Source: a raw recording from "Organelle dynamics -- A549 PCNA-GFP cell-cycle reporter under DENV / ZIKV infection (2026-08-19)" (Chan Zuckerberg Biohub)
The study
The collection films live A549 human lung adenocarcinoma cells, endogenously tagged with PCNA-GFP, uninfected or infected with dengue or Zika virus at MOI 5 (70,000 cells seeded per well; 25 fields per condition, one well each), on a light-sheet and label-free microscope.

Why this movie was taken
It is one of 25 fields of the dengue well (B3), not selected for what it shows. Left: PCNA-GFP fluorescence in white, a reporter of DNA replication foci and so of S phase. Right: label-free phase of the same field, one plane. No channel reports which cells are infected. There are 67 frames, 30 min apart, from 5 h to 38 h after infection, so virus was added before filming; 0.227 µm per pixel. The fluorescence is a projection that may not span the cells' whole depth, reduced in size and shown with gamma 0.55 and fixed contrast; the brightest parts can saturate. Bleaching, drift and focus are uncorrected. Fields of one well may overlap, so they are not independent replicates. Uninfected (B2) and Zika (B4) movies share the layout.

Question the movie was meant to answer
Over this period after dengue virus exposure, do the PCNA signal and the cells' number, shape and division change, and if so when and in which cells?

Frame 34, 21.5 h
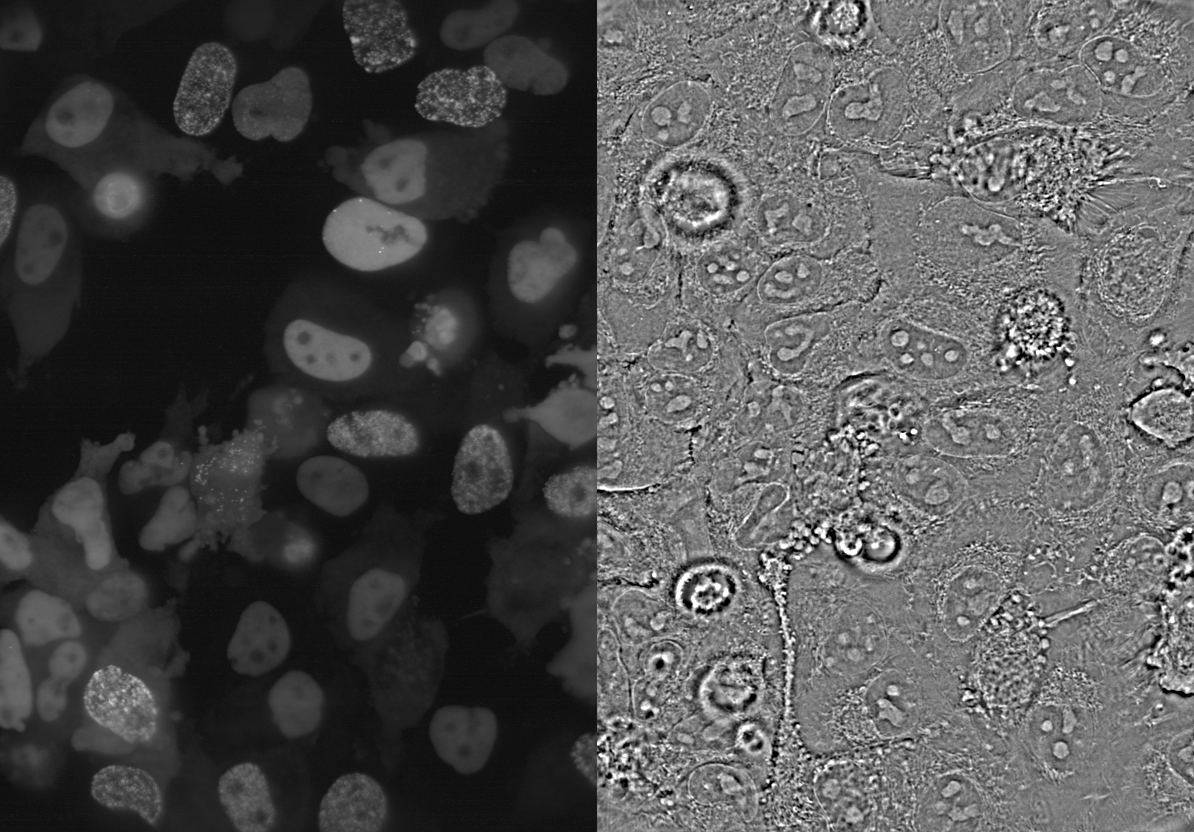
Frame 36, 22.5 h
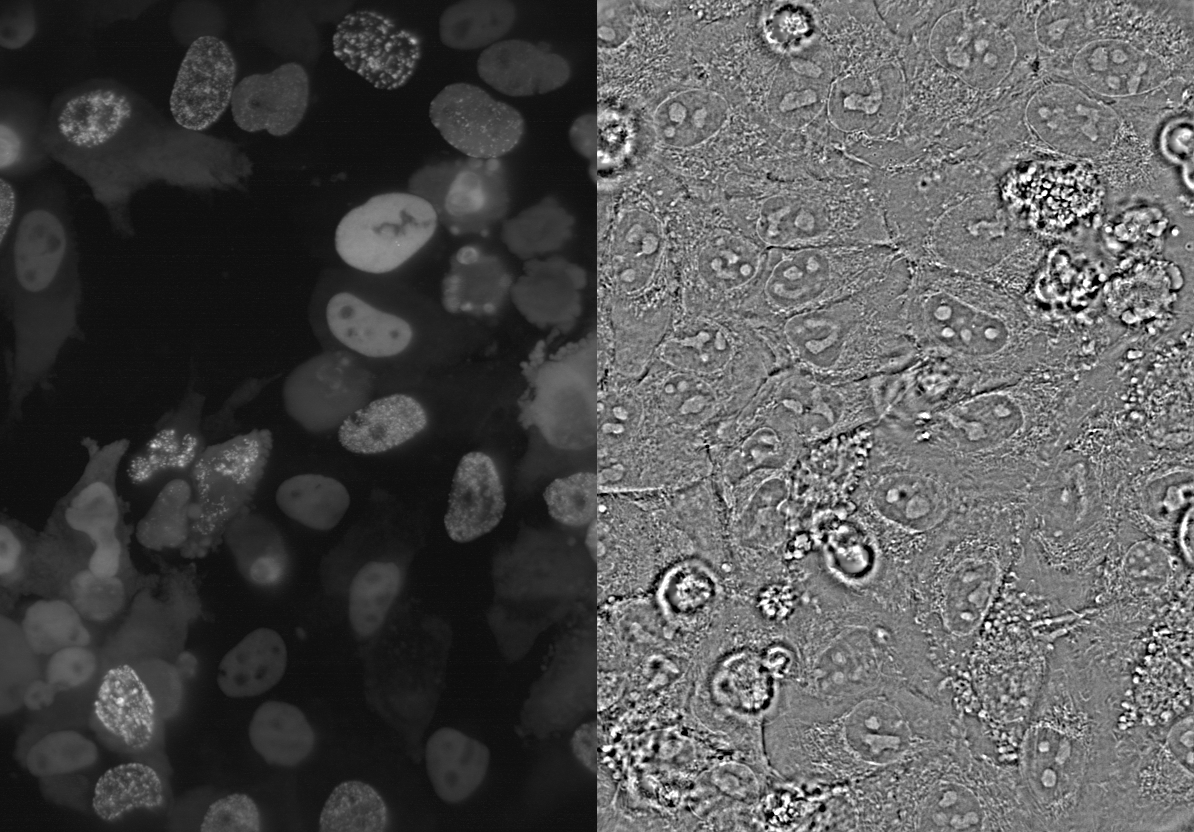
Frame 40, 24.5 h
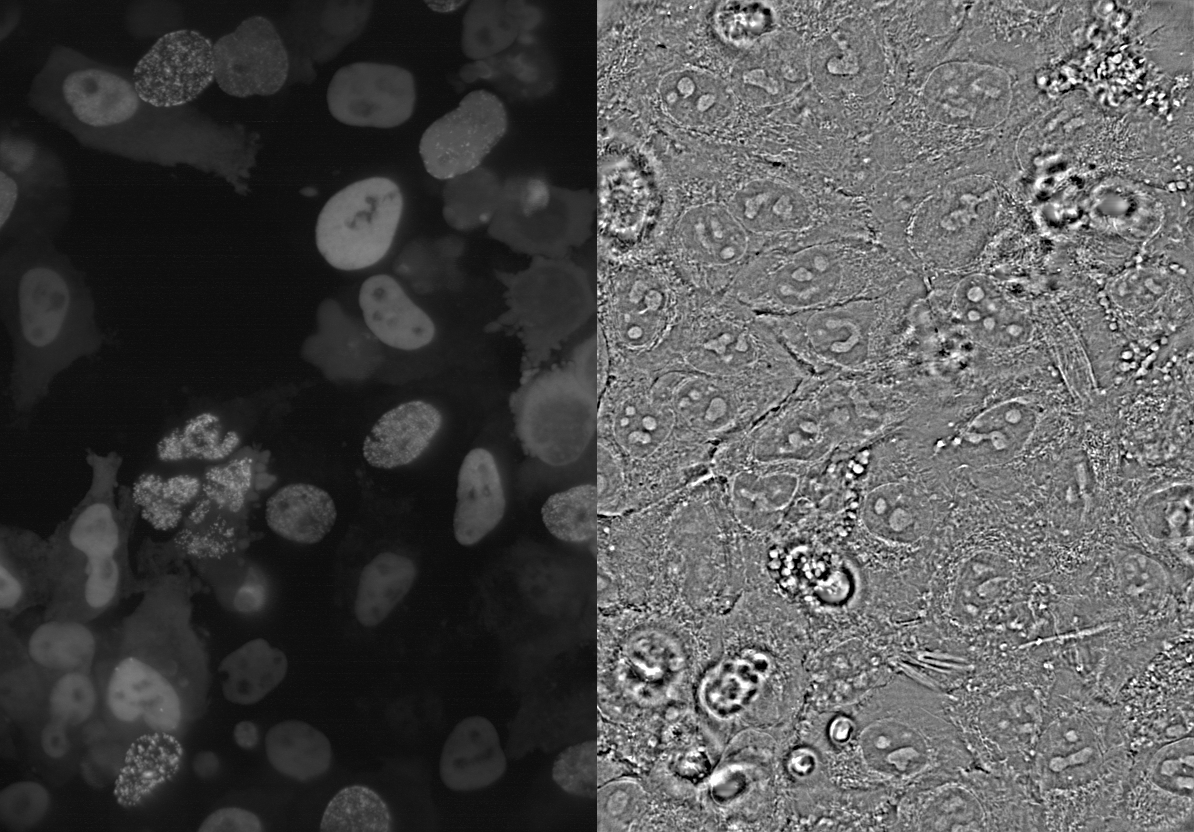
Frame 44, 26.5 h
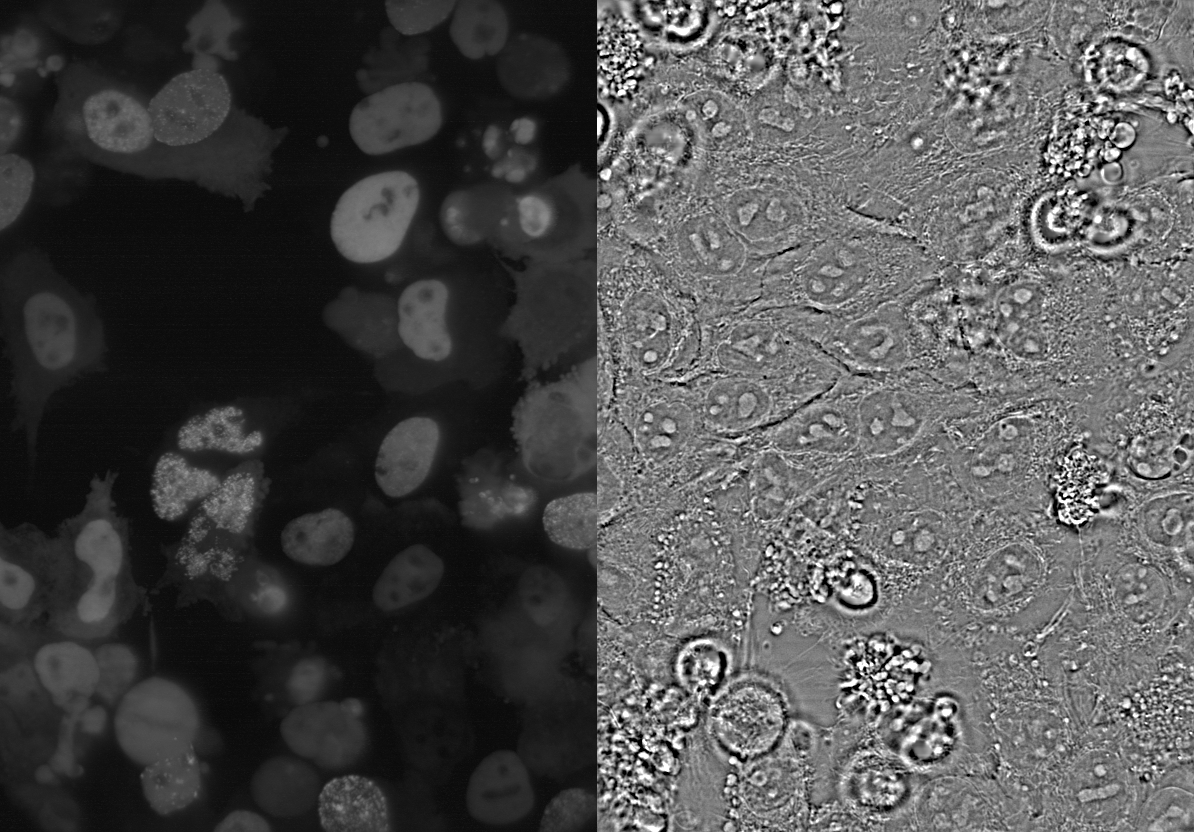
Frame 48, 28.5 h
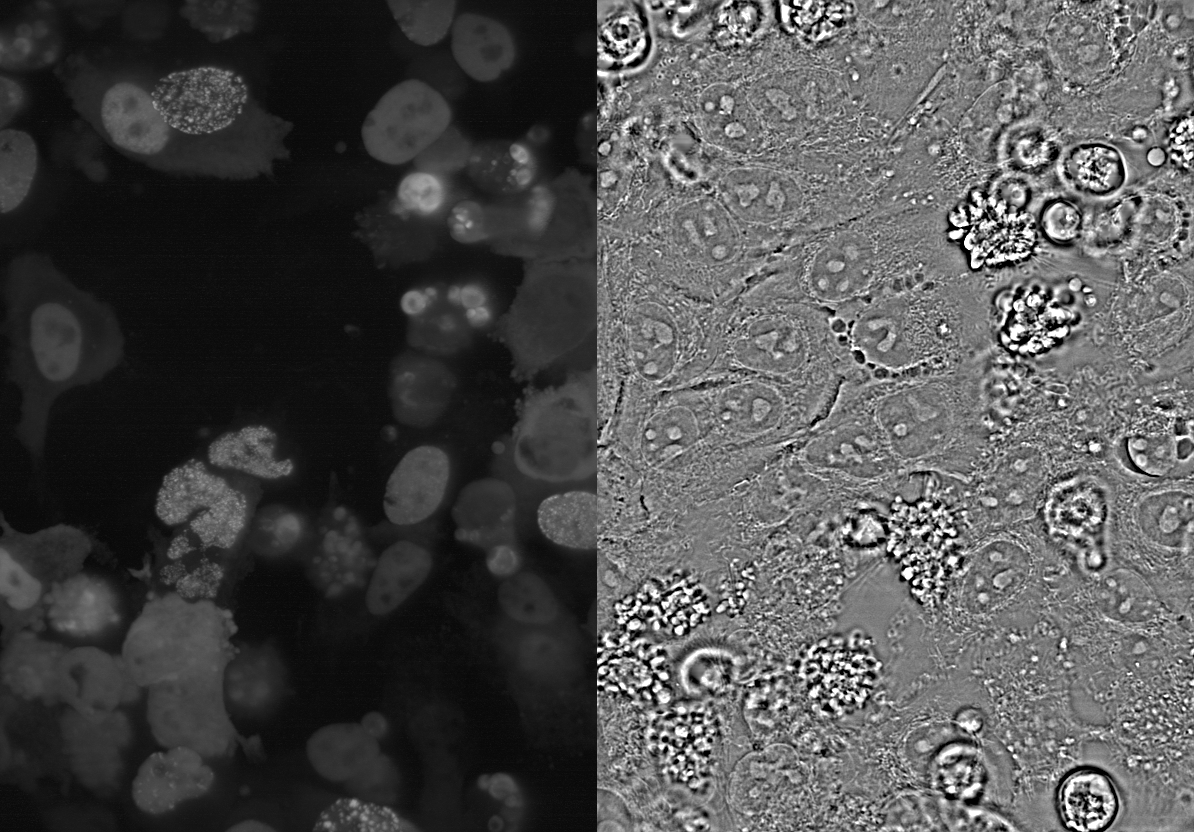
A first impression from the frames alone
Late-born daughters stay at equal nuclear and cytoplasmic PCNA for 5-15 h, which looks more like a leaky or unsealed nucleus than a simple import block. Frames: daughters of the 6.5-10.5 h divisions regain PCNA-bright nuclei within one to two hours. The late daughters flatten but stay almost evenly filled. The 27.0 h pair show neither a bright nucleus nor a clear dark nuclear shadow before they collapse at 34.5 and 36.5 h. The 22.5 h pair still look this way at 38 h, so the state does not kill quickly. Knowledge: assembled PCNA-GFP trimers are too large for easy passive entry, so a sealed nucleus with blocked import should exclude PCNA. Inference: near-equal signal favours permeable or incompletely rebuilt envelopes, or lost nuclear retention. Dengue-linked loss of nucleoporins would fit but is untested. Projection of cytoplasm above and below the nucleus could hide a shadow.

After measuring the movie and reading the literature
Some dengue-well daughters slowly refill nuclear PCNA
In the dengue well, six measured late-born cells were slower than six uninfected ones to gather a DNA-replication protein back into the nucleus after division, and in one of them the nucleus kept the protein out for hours rather than looking leaky; whether the virus causes this is untested.

Untested first: nothing here marks infection, leakage, import or the envelope. Virus as cause, and mechanism, are inference.

At mitosis PCNA spreads through the cell and should soon return to daughter nuclei. I measured nuclear/cytoplasmic PCNA in seven late cells of the dengue well. Of six scorable at 2-3 h, 6 of 6 were below 1.5 (0.53-1.35); all six uninfected daughters reached at least 1.5 by about 2 h, one only just at 1.51, including a pair born at 35.5 h. At about 5-7 h five of the six dengue cells were still about 1.2 or less; one, the 19.5 h cell, had recovered by 3.5 h. These came from four mothers, chosen by eye, so they give no frequency.

The lower-left pair was as described: a bright-nucleus mother, then almost even daughters until collapse. The right upper cell was not. Its outlined nucleus was darker than its cytoplasm, 0.53-0.63 for six hours and 0.72-0.78 to 38 h. By the first reader's own logic this favours a closed nucleus with poor import over a leak. It is one cell, at the frame edge, with cleavage not clearly seen. The lower-right daughters could not be scored.

Field 0008 repeats slow return: one daughter near 1 for 5.5 h, then about 2; its sister's values are erratic (1.35 and 1.43 at 3-4 h, below 1 later). A pair born there at about 11 h starts dark and refills over 3-6 h. Field 0087 is uncertain. One Zika daughter recovered to 2.4.

Against a dengue effect: slow dengue-well cells occur by 11 h, an evenly filled cell is present from the first frame of 0087, and a multinucleate cell in a folder that is probably uninfected 0039 is slow too. Two lower-left values (1.66, 1.22) contradict evenness, though measured against thin margin. An uninfected daughter read 1.10 at 1 h.

Could the image processing produce this? Gamma was undone and little was saturated. Projection can pull a dark or bright nucleus towards 1, so the lower-left evenness may partly be haze. It would weaken, not create, the dark nucleus, though a granular zone beside it is also dark.

Nearest opened paper: PMC7354628, nucleoporin loss in dengue-infected Huh-7; PMC3966871 reports lower KPNA2 in infected A549 but no nucleus-to-cytoplasm shift in bulk. Left as new is slow PCNA return followed live in daughters; searches found no report of it, and the record has no paper. All divisions, measured blind, with NLS and inert reporters and NS3 staining, would decide.

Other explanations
Leaky or unsealed nuclei (first reader): about 20%. For: lower-left pair near 1 (2 of 7 cells). Against: exclusion in the right upper cell; late refilling in 0008. Slow passive entry through intact pores or projection haze would also give about 1.

Abnormal mitosis or nuclear reassembly unrelated to virus: about 15%. For: the slow multinucleate cell in the probable uninfected folder; possible failed cleavage of the right upper cell. Against: ordinary single nuclei in the 0008 pair.

General sickness or loss of PCNA retention before death: about 12%. For: the lower-left pair dies at 7.5-9.5 h. Against: the right upper cell and the 0008 upper daughter last at least 14 h.

Thickness, projection and circle placement, with selective picking: about 8%. For: two values changed with a thin-margin circle, and the lower 0008 series is erratic. Against: a projection cannot by itself create the dark outlined nucleus.

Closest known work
Nearest opened: PMC7354628 (passages). Dengue and Zika NS2B3 alter Nup153, Nup98, Nup62/TPR and envelope appearance in Huh-7 by 24-48 h. Same: flavivirus and nuclear-transport machinery. Differs: fixed cells and blots, no PCNA; no daughter-cell measurement in the passages I read. Left as new: slow or failed PCNA return after division, followed live.

PMC3966871 (opened, passages): dengue-2 A549 proteomics; KPNA2 about 0.56-0.61 of mock. It found no protein falling in the nucleus while rising in the cytoplasm, which speaks against a population-wide shift but would miss rare divided cells.

PMC11379398 (opened, passages): Drosophila Ankle2/BAF/Lamin loss gives post-mitotic nuclear defects and apoptosis; no virus.

Abstract only: PMC11796389 (Zika NS4A and ANKLE2), PMC10778312 (viruses and importin alpha), PMC5464964 (endogenous PCNA reporter).

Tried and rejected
Lower-right 21.5 h daughters: nucleus not locatable. 0087 before 8 h: nucleus hidden in phase. Lower-left 1.66 and 1.22: reported, but thin-margin circles. Whole dark area of the right upper cell as nucleus: part is a granular zone, so circles stayed inside the phase outline. Strict early/late switch: rejected. Not done: census of all divisions, blinded circles, automatic segmentation, numeric ratios in the probable 0039 folder, early-division ratios, statistics; too few calls remained.

